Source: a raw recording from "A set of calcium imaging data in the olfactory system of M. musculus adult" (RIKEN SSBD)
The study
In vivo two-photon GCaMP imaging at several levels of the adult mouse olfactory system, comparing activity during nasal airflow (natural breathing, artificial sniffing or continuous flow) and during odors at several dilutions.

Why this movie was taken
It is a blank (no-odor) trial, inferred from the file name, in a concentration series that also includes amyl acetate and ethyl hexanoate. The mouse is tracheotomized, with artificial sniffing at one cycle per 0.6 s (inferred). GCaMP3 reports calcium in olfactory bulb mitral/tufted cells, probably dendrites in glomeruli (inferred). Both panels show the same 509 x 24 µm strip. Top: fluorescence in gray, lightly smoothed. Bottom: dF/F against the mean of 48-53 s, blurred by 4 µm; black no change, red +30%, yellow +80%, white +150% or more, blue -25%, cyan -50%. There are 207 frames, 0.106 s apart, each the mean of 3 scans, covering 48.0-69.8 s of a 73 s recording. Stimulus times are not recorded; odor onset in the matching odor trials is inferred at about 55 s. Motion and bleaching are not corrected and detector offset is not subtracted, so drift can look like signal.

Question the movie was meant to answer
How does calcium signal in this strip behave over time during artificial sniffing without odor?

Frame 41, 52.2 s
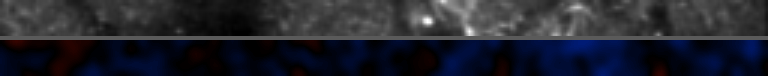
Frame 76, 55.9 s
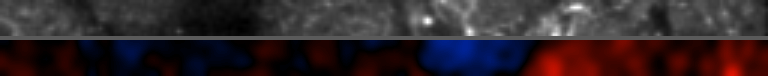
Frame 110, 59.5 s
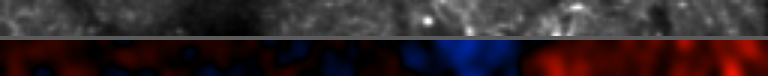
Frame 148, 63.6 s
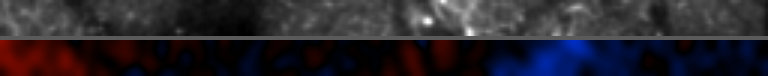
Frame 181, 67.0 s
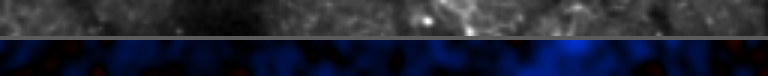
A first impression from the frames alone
Local, decaying calcium transient in a trial inferred to have no odor. The frames show both fields brightening strongly at 55.9-56.0 s. A milder rise at 55.4 s may be a first step, but is no larger than some earlier sniff peaks. The kymograph shows the following sniff peaks shrinking over about 5 s. The dim gap inside the responding region gains little, and the rise ends along an oblique border visible in the raw fluorescence, so the change follows tissue structure. By the earlier notes, it falls in the odor window of the series, in fields that respond to amyl acetate, but the bright-process field does not join and ethyl hexanoate trials lack it. Inference: trace odor reaching only the most sensitive receptors, a change in air composition or pressure, spontaneous glomerular activity, or a local depth shift.

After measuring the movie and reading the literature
Blank trial shows weak response with unshifted timing
In one mouse trial labelled as having no odor, part of the smell center brightened for about five seconds near the usual odor period, but its rhythm with the artificial sniffs kept its timing in 8 of 8 sniffs, whereas amyl acetate clearly shifted that timing in the same tissue.

The event is real but single: one blank trial in one mouse, with no second blank and no stimulus log, so its cause is untested. During 48-55 s, the curved-process field and the tissue beyond the dim gap follow each artificial sniff with small calcium waves. At 56.0 s both step up, and one-sniff means reach 18% and 21% above baseline, beyond every pre-odor window in five movies. The far-right field returns near 61 s, about when odor-trial responses collapse. Sideways motion is excluded: jitter is a tenth of a pixel and lateral gradients explain 2-4% of the map. Focus change is unlikely, because the adjacent bright-process field keeps its sharpness and dips, although the far-right field does look sharper and no reference channel exists. Frame averaging is the same in all movies and cannot make the rise.

Two details of the first description change. The dim gap gains as much as its neighbours in relative terms (15%), and the far-left field brightens too, by 12%, until 63 s.

The informative feature is timing within the sniff. Amyl acetate moves the far-right field's peak 61-69° earlier and the curved-process field's 23-28° later. In the blank both stay within 20° of baseline in 8 of 8 sniffs; with amyl acetate the far-right field does so in 0 of 16. The far-right rhythm exceeds its largest earlier sniff in 8 of 8 sniffs; the curved-process field does so in only 2 of 8. The far-left field shifts 16°, no more than between the two halves of its own baseline.

Scaled amyl acetate added to the blank's quiet sniffs should have moved the far-right field about 20°, and no resample reached the observed 0°; in the curved-process field one of four such tests is borderline. The bright-process field is not excited, and the far-left field rises although amyl acetate 1:2700 lowers it. Amyl acetate carry-over is therefore disfavoured, assuming linear mixing.

The nearest paper opened says, citing the probable source, that stronger airflow enlarges responses without changing phase and odors shift phase (PMC12506969). The blank looks airflow-like by that rule, but it begins one sniff late, other sniff-driven fields do not grow, and neither ethyl hexanoate trial shows it. Some odors also act without a phase shift. I favour an unlabelled weak stimulus in the blank line (about 40%) over a flow change or a spontaneous rise in excitability (25% each). Repeated blanks with flow and photoionization logs, and the 1:8100 amyl acetate trial, would decide.

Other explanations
1) Airflow-type gain change, from a flow or pressure difference in the blank line (about 25%). For: larger F amplitude at unchanged phase, which PMC12506969 attributes to airflow increases. Against: C and D are sniff-modulated but do not grow, and E exceeds its largest pre-odor sniff in only 2/8; onset is one sniff late; 0 of 2 ethyl hexanoate trials show an E/F rise, so it is not a valve effect common to all trials. 
2) Spontaneous or state-dependent rise in excitability (about 25%). For: one event only; A lasts longer than E/F; A and D also co-fluctuate afterwards. Against: start and end near the odor window, and no comparable event in about 33 s of pooled pre-odor time, which is short. 
3) Dilute amyl acetate carry-over (about 6%). For: E and F are amyl acetate fields and E is graded with dose. Against: scaled amyl acetate increments injected into the blank's own quiet sniffs give F shifts of 19-22° (intervals spanning 10 to 31), observed 0°; none of 4000 resamples reached 0° in 4 of 4 comparisons. E is less decisive: 1:900 injected into pre-event sniffs gives -6° (-11 to 0), observed -1°, p about 0.05. D falls rather than rises; A rises although 1:2700 lowers it. Assumes linear mixing; a near-threshold odor could act later in the sniff. 
4) Focus shift or motion (about 4%). For: F looks sharper during the event (0.097 to 0.118), and a defocus-like term explains about a third of E/F spatial variance. Against: lateral gradients explain 2-4%; adjacent D keeps its sharpness (0.199, 0.196, 0.201); both ends rise while the middle falls.

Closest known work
NEAREST: PMC12506969 (passages opened) says, citing Iwata 2017, that more nasal airflow enlarges responses in several glomeruli without changing phase, while odors shift phase. Same: larger amplitude at fixed phase. Left as new: one unexplained event of this form in a trial labelled blank, with no known flow change, and phase used to judge a suspected contaminated blank. The principle itself is not new. 
PMC6597857 (passages opened): artificial inhalation with blank controls; small transients after odor are attributed to incomplete clearance, and clean-air responses occur in 9.5% of superficial tufted cells. No phase comparison in the passages read. 
PMC7378796 (passages opened): sniff-locked GCaMP signals in projection neurons and odor-evoked phase shift. No blank transient in those passages. 
PMC9352350 (passages opened): blank and solvent controls, washing between odor sets. Widefield sensory input. 
PMC8691435 (passages opened): clean-air glomerular responses in honey bee, arguing against contamination. Deliberate air pulses. 
PMC6325545 (passages opened): only the tuning of olfactometer flows to minimise pressure shock is relevant.

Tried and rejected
Processing as a cause: each frame is the mean of 3 scans of one strip, with no depth projection, giving about 5.6 samples per sniff. Averaging slightly blunts sniff peaks in all five movies alike and cannot create a 5 s rise in one. The phase method recovered synthetic shifts of 0, 25 and 60° as -5, 29 and 55° with noise. The 48-53 s reference sets only the zero. The excerpt omits 0-48 s, so earlier spontaneous events cannot be counted. 
Trial order from image displacement: global shifts form a series (0, -6.5, -7.1, -9.1, -10.7 px), but local shifts disagree (about 0 left-middle, -7 to -10 right, with vertical drift), so no order is claimed. 
Whole-strip map match: blank against amyl acetate 0.34 and 0.45, ethyl hexanoate -0.71 and -0.57; driven by D and F and by imperfect registration. 
Dark-region rise in odor trials is absent in the blank. 
Field B shifts in both ethyl hexanoate trials although its response is weak, but it varies too much between sniffs to be a primary test. Phase in F during ethyl hexanoate is scattered because its amplitude falls.

